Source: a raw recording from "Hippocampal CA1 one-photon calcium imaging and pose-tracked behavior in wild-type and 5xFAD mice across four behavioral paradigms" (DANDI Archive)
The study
The collection (201 sessions, 47 mice) was made for asking how hippocampal CA1 cells represent place, movement, objects and context across days, genotypes and treatments. Wild-type and 5xFAD (Alzheimer's model) mice received saline or the NMDA-receptor blocker MK-801 in some tasks.

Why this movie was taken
It is one recording of many, not chosen for what it shows. Mouse F20, a 12-month-old 5xFAD female, moves freely in a round 98 cm open field on day 2 of 3. The clip starts 113 s into the session, about 4 min after saline (control). Dorsal CA1 is filmed through a GRIN lens; virally expressed GCaMP6s brightens as calcium rises in active neurons. Left: fluorescence, fixed contrast. Right: local dF/F above each pixel's 30th percentile, diffuse background removed, black 0 to white +240.9%; field-wide changes show only on the left. 178 frames, 0 to 59.43 s, each averaging 10 raw frames (about 0.34 s), so faster changes are blurred. Pixels 2 µm. Motion-corrected by the authors; lossy compression leaves blocky texture. The animal is not visible. Scored separately: centre zone 1.7-10.3 and 43.8-48.5 s; longest rearing bouts 23.7-30.9 and 49.9-53.4 s; mean speed 2-15 cm/s per 2 s bin.

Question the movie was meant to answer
Which CA1 cells show calcium changes, when and where in the field, and do these relate to position, speed or rearing?

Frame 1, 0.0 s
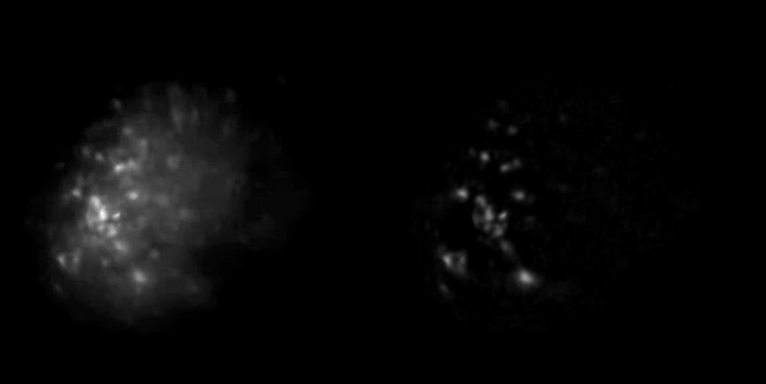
The neurons in view are probably mostly pyramidal cells of dorsal CA1, the output layer that combines input from CA3 and entorhinal cortex. In other work many of these cells act as place cells, firing in bursts when the animal crosses one part of an arena, while others follow speed or behaviours such as rearing. Each burst lets calcium into the soma, and GCaMP6s reports it as a quick rise and a decay lasting a second or more, so a bright cell may have fired slightly earlier. In 5xFAD mice amyloid builds up early, and by 12 months altered excitability and less reliable spatial coding are expected (PMC13558906 reviews the place-cell evidence); one saline-treated animal cannot test that here.

At this moment a sparse set of cells, roughly fifteen to twenty, is above its own baseline, the strongest a soma alone at the lower edge of the populated region. The crowded cluster is by far the brightest in raw fluorescence, yet its rise, about a doubling, only matches that of several dimmer somata, so much of its brightness is resting signal or dense expression. A round soma above it is visible yet nearly absent in dF/F, and so is quiet. Few cells are resolved across the other half of the lens, probably from uneven expression or focus. The mouse has not yet entered the centre.

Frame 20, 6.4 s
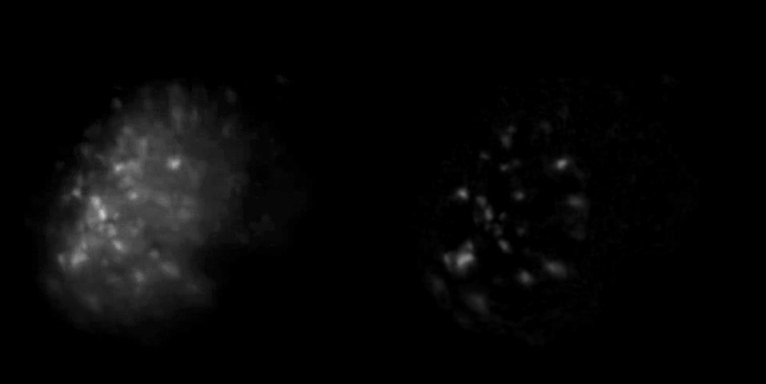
CA1 cells are being recruited one after another rather than together, while those already active fade, so the active set is partly renewed within about six seconds. A soma just below the crowded cluster and another across the lens are up by 1.0 s. A neighbour of the strongest starting soma then switches on, beginning to rise at or just before the scored centre entry (1.7 s) and peaking near 2.7 s. The round soma that was quiet at the start fires by 4.4 s, followed by cells in the lower marginal group, which are near their peak by about 6 s. Such staggering would fit place cells firing as the mouse crosses successive fields, but the mouse averages only 2-3 cm/s from 4 s on, so little ground is covered, and one pass cannot separate place from speed or chance.

The cluster and the starting soma decline gradually over the whole interval, longer than a single GCaMP6s decay usually lasts; probably firing tapers off, or strong expression buffers calcium and slows its clearance. One marginal soma instead dims and then brightens again at 5.4 s, suggesting a second burst. The broad, faint patches are probably defocused cells or processes.

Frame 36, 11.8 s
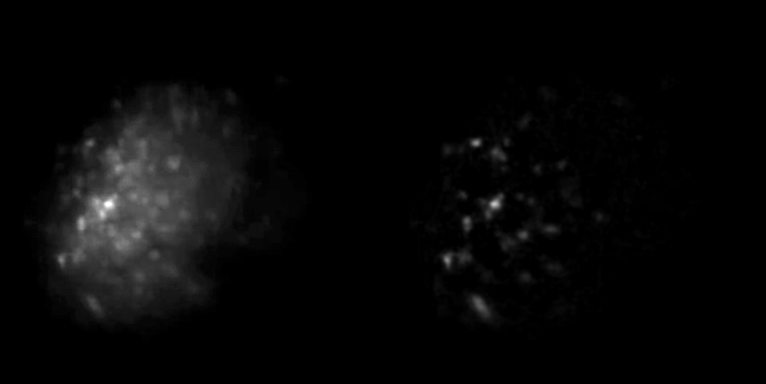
CA1 replaces its active set again, and neighbouring cells do so independently. In the lower marginal group the larger member holds until about 7.5 s and then fades, while its outer neighbour rises from 6.4 s, peaks near 7.7 s and outlasts it. An upper soma comes on almost with it, by 6.7 s. An elongated element at the lower edge, perhaps a tilted or defocused soma, climbs to about 8.4 s and then declines over several seconds, which suggests continued firing or slow calcium clearance rather than one brief burst.

The strongest new event is one cell beside the crowded cluster: little raised at 9.1 s, it is on by 10.1 s, peaks near 10.7 s and remains high at 11.8 s. Its neighbours brighten far less, and scattered light may explain that. A cell on the upper margin joins by 10.7 s, and a marginal soma beside the cluster and a weaker one below it by 11.8 s, as the isolated round soma fades. This turnover straddles the scored centre exit at 10.3 s, but the cluster cell starts before it, so boundary crossing alone is not its trigger; location, speed or chance remain possible.

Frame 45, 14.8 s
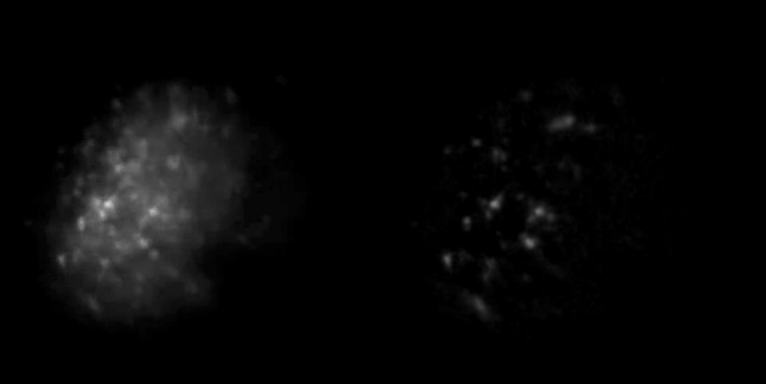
CA1 keeps replacing its active set as the mouse leaves the middle zone and reaches the wall at 12.3 s. A cell on the inner side of the lower marginal group starts about then and is clear by 12.8 s, so for this cell the crossing cannot be excluded as a trigger. The later onsets have no zone crossing, so boundaries cannot be what drives every turnover. A soma below the crowded cluster starts by 13.4 s and is strong by 14.1 s; it appears to be a close neighbour of the cell raised at 11.8 s, not the same one. A third, deeper in the field's interior, is barely up at 13.8 s but prominent by 14.1 s and still high at 14.8 s. That fast rise suggests a burst of spikes.

In the sparse upper region, one broad source brightens at 13.4 s and weakens before its neighbour rises from 14.1 s. They are probably two cells out of focus, so that region is not silent.

The bright cluster cell and the upper marginal cell decay over about three seconds, consistent with reduced firing plus slow GCaMP6s decay.

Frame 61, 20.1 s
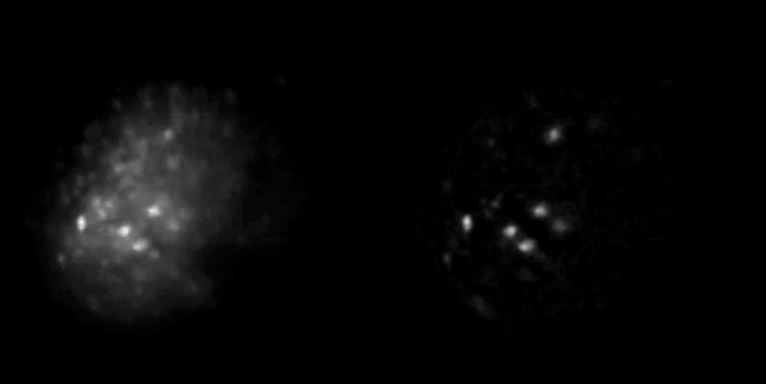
CA1 passes through a quieter spell and then, for the first time here, several separated cells rise almost together. Until 18.5 s most earlier responders decay while the mouse moves slowly along the wall, and a brief scored rear (16.9-17.7 s) brings in no clear new cell. The exception comes just before it, in the upper region, where a compact soma comes on by 15.8 s, peaks near 16.5 s and fades slowly to 20.1 s.

A previously quiet soma below the crowded cluster is faintly raised at 19.1 s, and by 20.1 s it is strongly active along with the marginal soma beside the cluster, the interior soma rising for a second time, and a cell at or right next to the one active at 14.1 s. A dimmer fifth joins. The cluster stays flat, so this is not a field-wide brightness change.

Shared drive is a likely cause: overlapping place fields, a common response to movement, or a ripple-like population burst during a pause, since mean speed was only 2-4 cm/s from 16 to 20 s. Onsets within about a second cannot prove spike synchrony, and neither a zone crossing nor a scored rear coincides.

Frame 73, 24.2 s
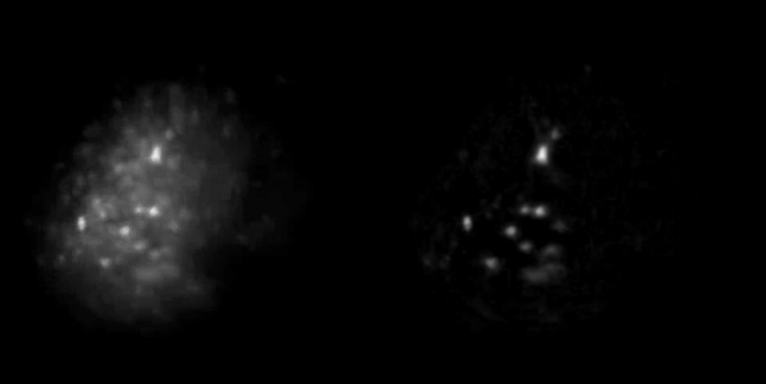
CA1 lets its co-active group run down, then recruits a second set around the scored rearing onset at 23.7 s. The group's members top out between 20.1 and 20.8 s, the interior soma and the dimmer fifth cell last, so their firing was not tightly aligned. They then fade gradually over about four seconds without obvious new bursts, as expected if a shared episode of firing ended and GCaMP6s calcium signals decayed slowly. A brief scored rear at 21.4-22.0 s passes without a clear new cell.

From 22.8 s, while the mouse crosses the middle zone (21.9-23.9 s), a close neighbour of that interior soma switches on. A soma in the lower part of the field is clear by 23.5 s, and another in the upper region climbs from faint to the strongest in view by 24.2 s. Because these onsets precede or straddle the rear, preparation, slowing, location or the crossing could drive them as well as rearing itself.

A broad lower patch brightens with the background haze, probably from defocused cells or neuropil. A slight focal shift is possible, though resolved somata stay sharp.

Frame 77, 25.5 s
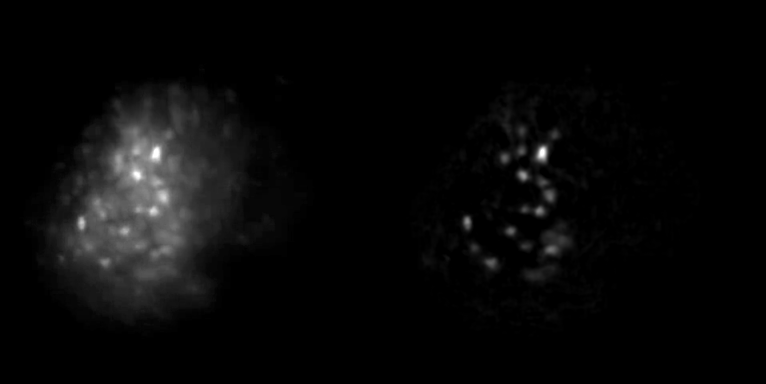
CA1 recruits a denser group while the scored rear is under way, and these onsets, unlike the last set, all follow its start at 23.7 s. A soma beside the interior pair appears by 24.5 s and strengthens to 25.2 s. A second, between that pair and the bright upper soma, is faint at 24.8 s and strong by 25.5 s. A neighbour joins by 25.2 s, and several dimmer ones by 25.5 s, including one near the lower margin. Staggering over about a second suggests shared drive rather than one synchronous discharge. Rearing-related input is a candidate, but location or a pause is not excluded.

The upper soma stays very bright, so its firing probably continues, whereas the cell below the cluster and the pair's dimmer member decay. Haze also rises among the new cells, probably from defocused somata and neuropil. It may blur neighbours together, but separate compact peaks and differing onsets argue against scattered light or a focus shift alone.

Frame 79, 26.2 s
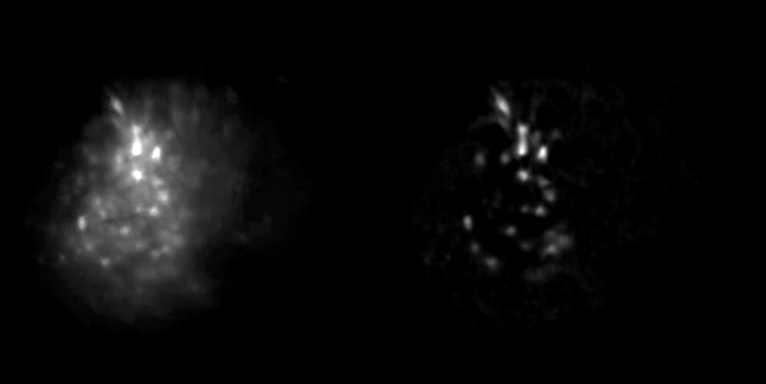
CA1 adds its strongest new signals of the rear about two seconds after its scored start, now in the upper region. Two faint, vertically aligned spots already present at 25.5 s brighten together and join into a dumbbell by 25.9 s, and the lower one rivals the bright upper soma by 26.2 s. Their shared timing and the bridge between them suggest one neuron with a calcium-filled proximal dendrite, though two adjacent somata with overlapping scatter would look similar.

At the upper margin, a previously silent spindle-shaped element with a fainter tail rises in step. It could be a horizontally oriented interneuron or a tilted pyramidal cell, but off-axis lens aberration also stretches somata. Because nearby cells hold position and sharpness, a focus shift is unlikely.

A dimmer soma farther out joins at 26.2 s, while the bright upper soma begins to decline. The rest hold or fade slowly, so the recruitment is selective. Shared rearing input remains possible, but these late onsets argue against a simple response to its start.

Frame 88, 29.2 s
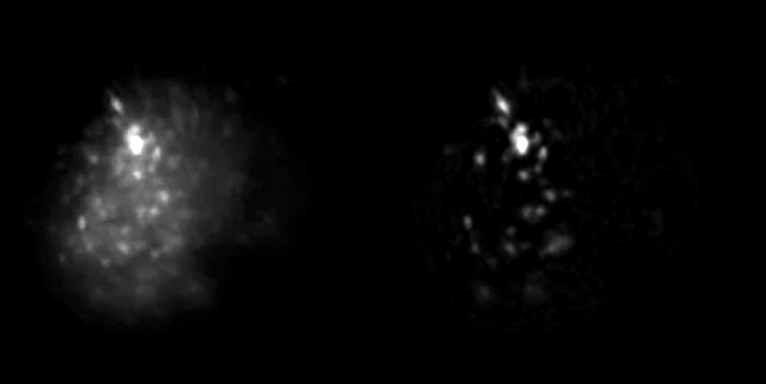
CA1 sustains its rearing-period activity in a few upper cells while most earlier responders run down and others take over, so the rear, still under way, does not hold one fixed ensemble active. Both halves of the dumbbell strengthen by 26.9 s, but the upper one then fades while the lower stays at the display ceiling through 29.2 s. That divergence favours two adjacent neurons over the soma and dendrite suggested earlier, although saturation could hide some decay in the lower one. A third source emerges against their side at 28.9 s and strengthens by 29.2 s, probably another neighbouring cell.

The spindle-shaped element and the outer soma peak around 27 s and dim slowly, as does the formerly bright upper soma, consistent with less firing and slow GCaMP6s decay. Lower in the field, one interior soma peaks near 27.5 s, and a partner beside another, with a cell nearer the lower margin, rises by 28.2 s. Rearing may supply shared input, but position or differing cell tuning could also explain such staggered onsets.

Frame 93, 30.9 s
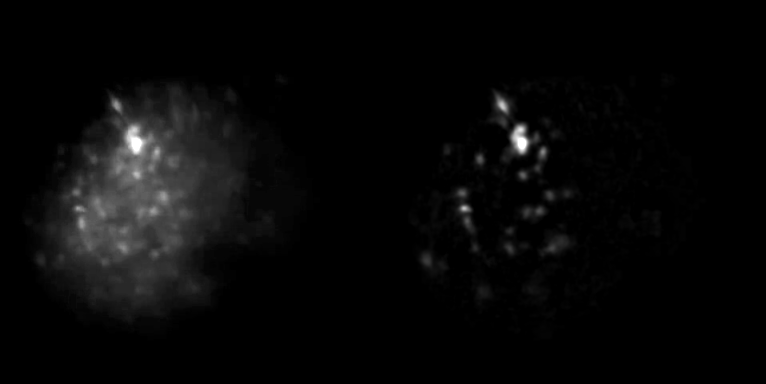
CA1 brings in a new local group late in the rear, along the outer margin of the populated region, while the upper ensemble runs down. Beside a marginal soma already active at 29.2 s, two neighbours rise: both are faint at 29.5 s and clear by 29.9 s, and the flattened nearer one is the brighter from 30.2 s. A thin streak trailing from the first soma strengthens over the same interval and weakens by 30.9 s. It may be a calcium-filled dendrite, though defocused cells in a row could look alike. Separate peaks and brightness courses suggest at least three neurons rather than one.

Farther out, a previously quiet cell appears at 30.6 s and is clearly up by 30.9 s, as the scored rear ends. These onsets come about six seconds or more after rearing began, so a simple onset response is unlikely; position, late rearing or preparation to descend remain possible.

The lower dumbbell cell shrinks slightly from saturation, and the outer upper soma dims, consistent with slow GCaMP6s decay.

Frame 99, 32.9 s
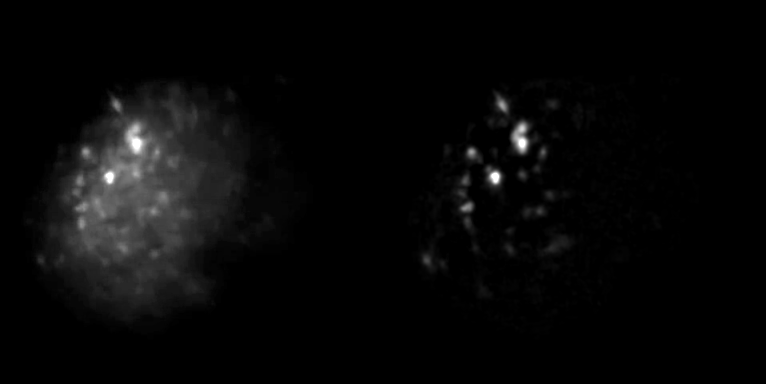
CA1 shifts its activity to a different set of cells just after the scored rear ends at 30.9 s, as the mouse passes through the middle zone and is back at the wall by 32.0 s. A previously silent soma, between the upper ensemble and the outer margin, is faint at 31.2 s, strong by 31.6 s and at the display ceiling from about 31.9 s. Its climb over several frames suggests a train of spikes. The small spot at its edge from 32.6 s may be a neighbour or proximal dendrite.

About a second later, several marginal cells follow nearly together. One beside a fading dim soma is faint at 32.2 s and clear by 32.6 s; another nearer the flattened cell appears by 32.6 s, while the flattened source broadens outward, probably because an adjacent cell joins. The dumbbell's upper half also brightens again at 32.2-32.6 s while the lower does not, further evidence for separate neurons. A second, brief scored rear (32.4-33.0 s) straddles these onsets, so rearing again, arriving at the wall or entering new place fields could each supply this shared drive.

The lower dumbbell cell, spindle-shaped element and interior cells dim gradually, so the rearing-period signal outlasts the long rear, through slow GCaMP6s decay, continued firing or both.

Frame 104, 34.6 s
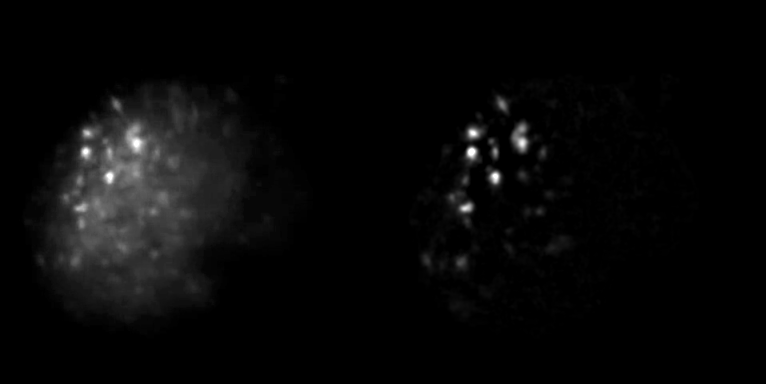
CA1 keeps recruiting cells one after another along the outer and upper margin, with the mouse at the wall and a brief scored rear (32.4-33.0 s) just ending as they begin. Onsets continue for over a second after it, so that rear alone does not readily explain the sequence. A marginal soma only moderately raised at 32.9 s climbs to the display ceiling by about 33.9 s, suggesting sustained firing. An elongated cell between it and the dumbbell appears at 33.2 s, and a small neighbour follows at 33.6 s as a diffuse source emerges outside the flattened cell. Another soma, just above the saturated marginal one, is faint at 33.9 s and very bright by 34.6 s. The flattened cell brightens again, and a lower marginal cell joins from 34.2 s.

Such a sequence would fit the mouse moving through successive place fields, though speed or chance could also produce it. Neighbouring CA1 cells do not code neighbouring places more than distant ones do in other work (PMC12933062), so this grouping may partly reflect where cells are well resolved. The dumbbell and spindle-shaped element keep decaying, with no sign of renewed bursts.

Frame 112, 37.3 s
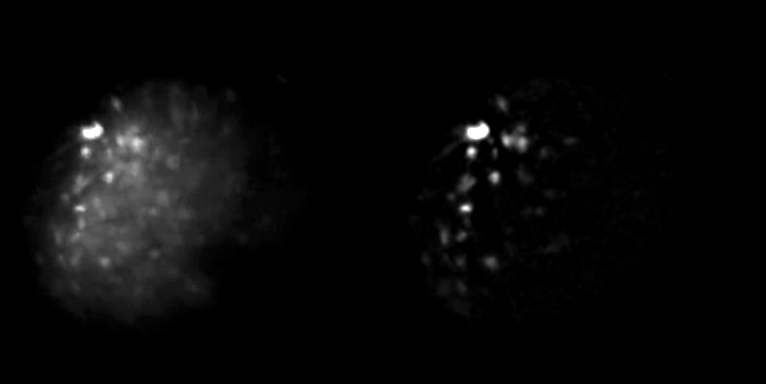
CA1 now produces its strongest local event so far, in the soma at the upper outer margin and a partner at its inner side. The partner is faint at 34.6 s, clear by 34.9 s, and by 35.6 s the two merge into one source that stays at the display ceiling, even in raw fluorescence, through 37.3 s. Prolonged bursting is likely, though saturation hides any decay. The delayed partner suggests two adjacent neurons, but a soma with a thick proximal dendrite remains possible. A thin, curved streak trailing outward becomes clearer by 35.9 s, probably a calcium-filled process. Amyloid-related hyperactivity is known in such mice, but a strong place-field burst in a healthy cell could look the same.

A second, weaker wave starts by 36.9 s: a cell beside the dumbbell and an elongated one at the lower margin rise, followed by 37.3 s by a tilted soma above the flattened cell and a lower interior cell. Their near-common timing suggests shared drive, again without a scored event. The older marginal and dumbbell cells decay.

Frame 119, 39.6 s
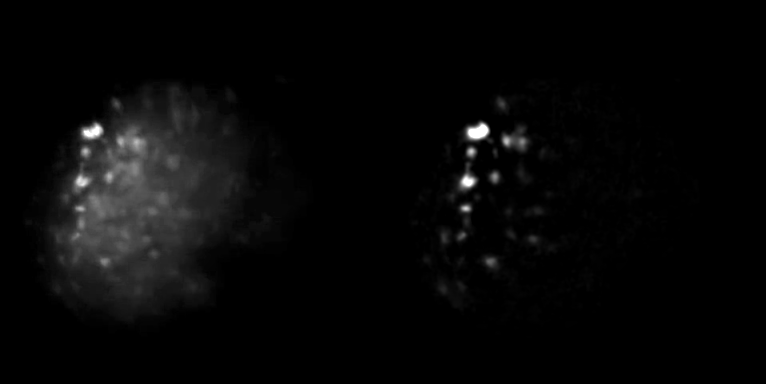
CA1 now concentrates its new activity in one marginal cell while most of the second wave runs down. The tilted soma above the flattened cell, diffuse at 37.3 s, gains a compact bright core by 37.6 s and reaches the dF/F ceiling by about 38.3 s, where it stays. A rise over about a second suggests a train of spikes. Its V shape could be a soma with branching dendrites or a newly active cell overlapping the earlier source. A thin line toward the soma above it becomes visible from 38.3 s, probably a calcium-filled dendrite.

The very bright upper pair remains saturated in dF/F, but in raw fluorescence a notch deepens between its lobes, favouring two adjacent cells whose signal is starting to fall. Its curved process fades by about 38.3 s, perhaps because thin processes clear calcium quickly, or because a weaker signal is lost sooner.

Two weak interior cells appear together by 37.9 s and then dim, while the dumbbell group and lower interior cell also decline. The mouse leaves the wall for the middle zone only at 38.6 s, after these onsets, and no rear is scored, so the crossing did not trigger them; location or movement remains possible.

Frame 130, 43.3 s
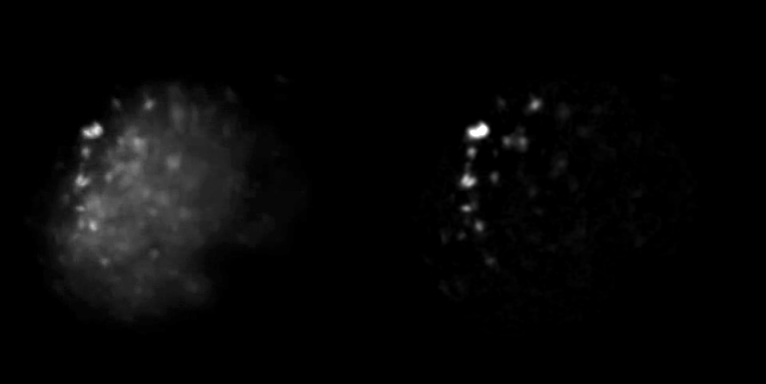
CA1 enters a quieter phase: most of its marginal and upper cells run down and only two compact new responses stand out. A soma on the upper margin, next to a persistently faint one, is clearly on by 40.3 s, strongest near 41.0 s, and then fades slowly, as a short burst followed by GCaMP6s decay would. The second, just inside the lower marginal column, appears by 42.6 s and is still up at 43.3 s. It precedes the scored centre entry at 43.8 s, so the crossing cannot have triggered it, though approach, a place field or chance could.

The very bright pair dims slowly in raw fluorescence yet stays saturated in dF/F almost eight seconds after reaching the ceiling. Continued firing or slow clearance of a very large calcium load could explain this; abnormal excitability cannot be inferred from it. The V-shaped cell dims while keeping both arms, so soma with dendrites and overlapping cells both remain possible. The isolated round soma that fired during the first centre visit brightens weakly at 43.3 s, perhaps starting another response.

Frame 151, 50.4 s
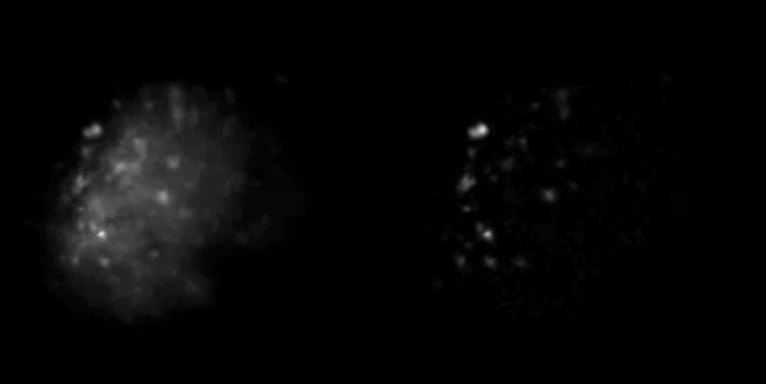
CA1 turns over its active set during the second scored centre visit (43.8-48.5 s), recruiting cells in sequence. By 44.3 s the round soma that fired in the first centre visit is strong again, at the same spot and after decaying to baseline between the visits, joined by a neighbour, an upper-region cell and a lower marginal one. That makes it the best candidate here for a cell preferring the centre, but in a population this size one or two such matches are expected by chance. Its rise from 43.3 s again argues against the boundary itself as trigger. A compact soma touching the cell that came on at 42.6 s is very bright by 45.7 s; a second interior soma and a lower cell follow by 47.0 s, then two flanking lower cells by 48.0 and 49.0 s. Successive place fields along the path could produce this order, though speed or chance could too.

The very bright pair finally drops from dF/F saturation, its inner lobe outlasting the outer, which further supports two neurons and a slowly clearing calcium load. Half a second into the next rear (from 49.9 s), no broad recruitment is visible. The V-shaped source only extends outward as its core dims, perhaps because an adjacent cell joins.

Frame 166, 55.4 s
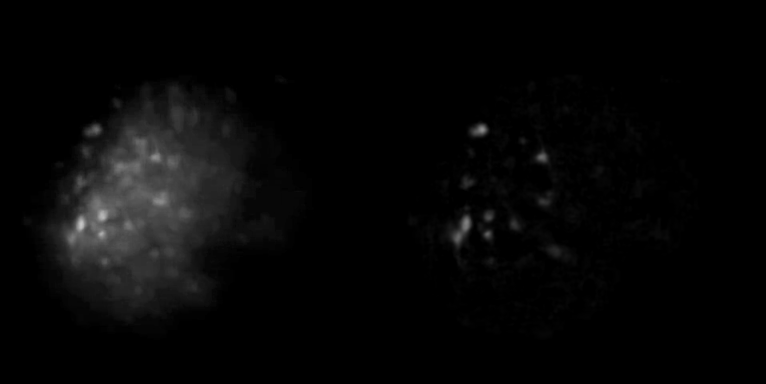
CA1 stays quiet through the second scored rear (49.9-53.4 s), then recruits a new set once it ends. The lull began about two seconds before the rear, and until 53.7 s the interior, lower and V-shaped sources mostly fade and no strong new soma appears, unlike the dense recruitment during the first rear, which was also at the wall. Rearing alone is therefore not enough to engage this population; place, head direction or the length of the bout may matter.

By 54.4 s an upper soma, at or very near the place of the one that brightened as the first rear began, and a broader interior one below the crowded cluster come on. By 55.4 s an elongated marginal cell, a diffuse neighbour outside it and a soma just above the compact bright cell have risen strongly from near silence, so they probably fired bursts. The fading second interior soma also re-brightens slightly with its peak shifted, suggesting an adjacent cell. Fine lines from the upper soma and marginal group are probably dendrites.

New activity followed the first rear too, and the mouse now moves off at about 14 cm/s, so descent or renewed walking could provide shared drive, but two transitions cannot establish that. The very bright pair keeps decaying slowly.

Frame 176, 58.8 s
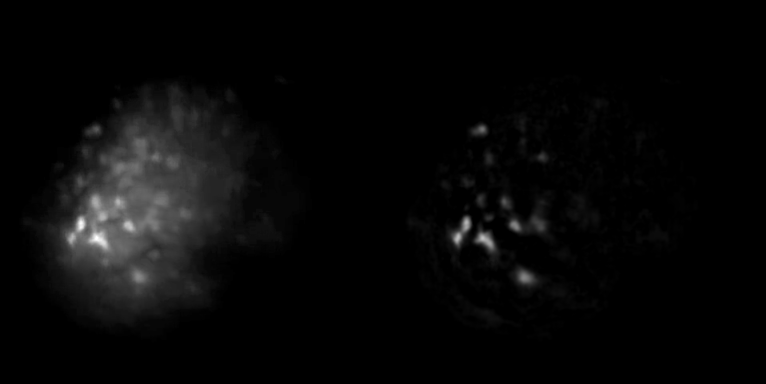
CA1 recruits two further waves after the rear, about 3 and 5 s past its scored end, so descent from it alone cannot explain them. In the first, the broad interior soma that came on at 54.4 s fires again and becomes very bright by 56.4 s, and a thin process running from it stands out, probably a calcium-filled dendrite. The elongated marginal cell peaks near 56 s, dips and rises again by 57.1 s, so it probably fired a second burst. Its outer neighbour, diffuse before, gains a compact core. A soma above them joins, while the upper soma decays.

The second wave starts by 58.1 s with a triangular source beside the lower compact cell and a lower one, diffuse at first. By 58.8 s the first is intensely bright with several arms, suggesting a soma with proximal dendrites or overlapping neighbours, and the second is much stronger. A spot along the thin process brightens as the interior soma dims, so it is probably another cell. This wave coincides with a brief scored rear (58.1-58.9 s), although both sources are already faintly rising as it begins; rearing, slowing to a stop or place could each supply shared input. The very bright pair keeps decaying.

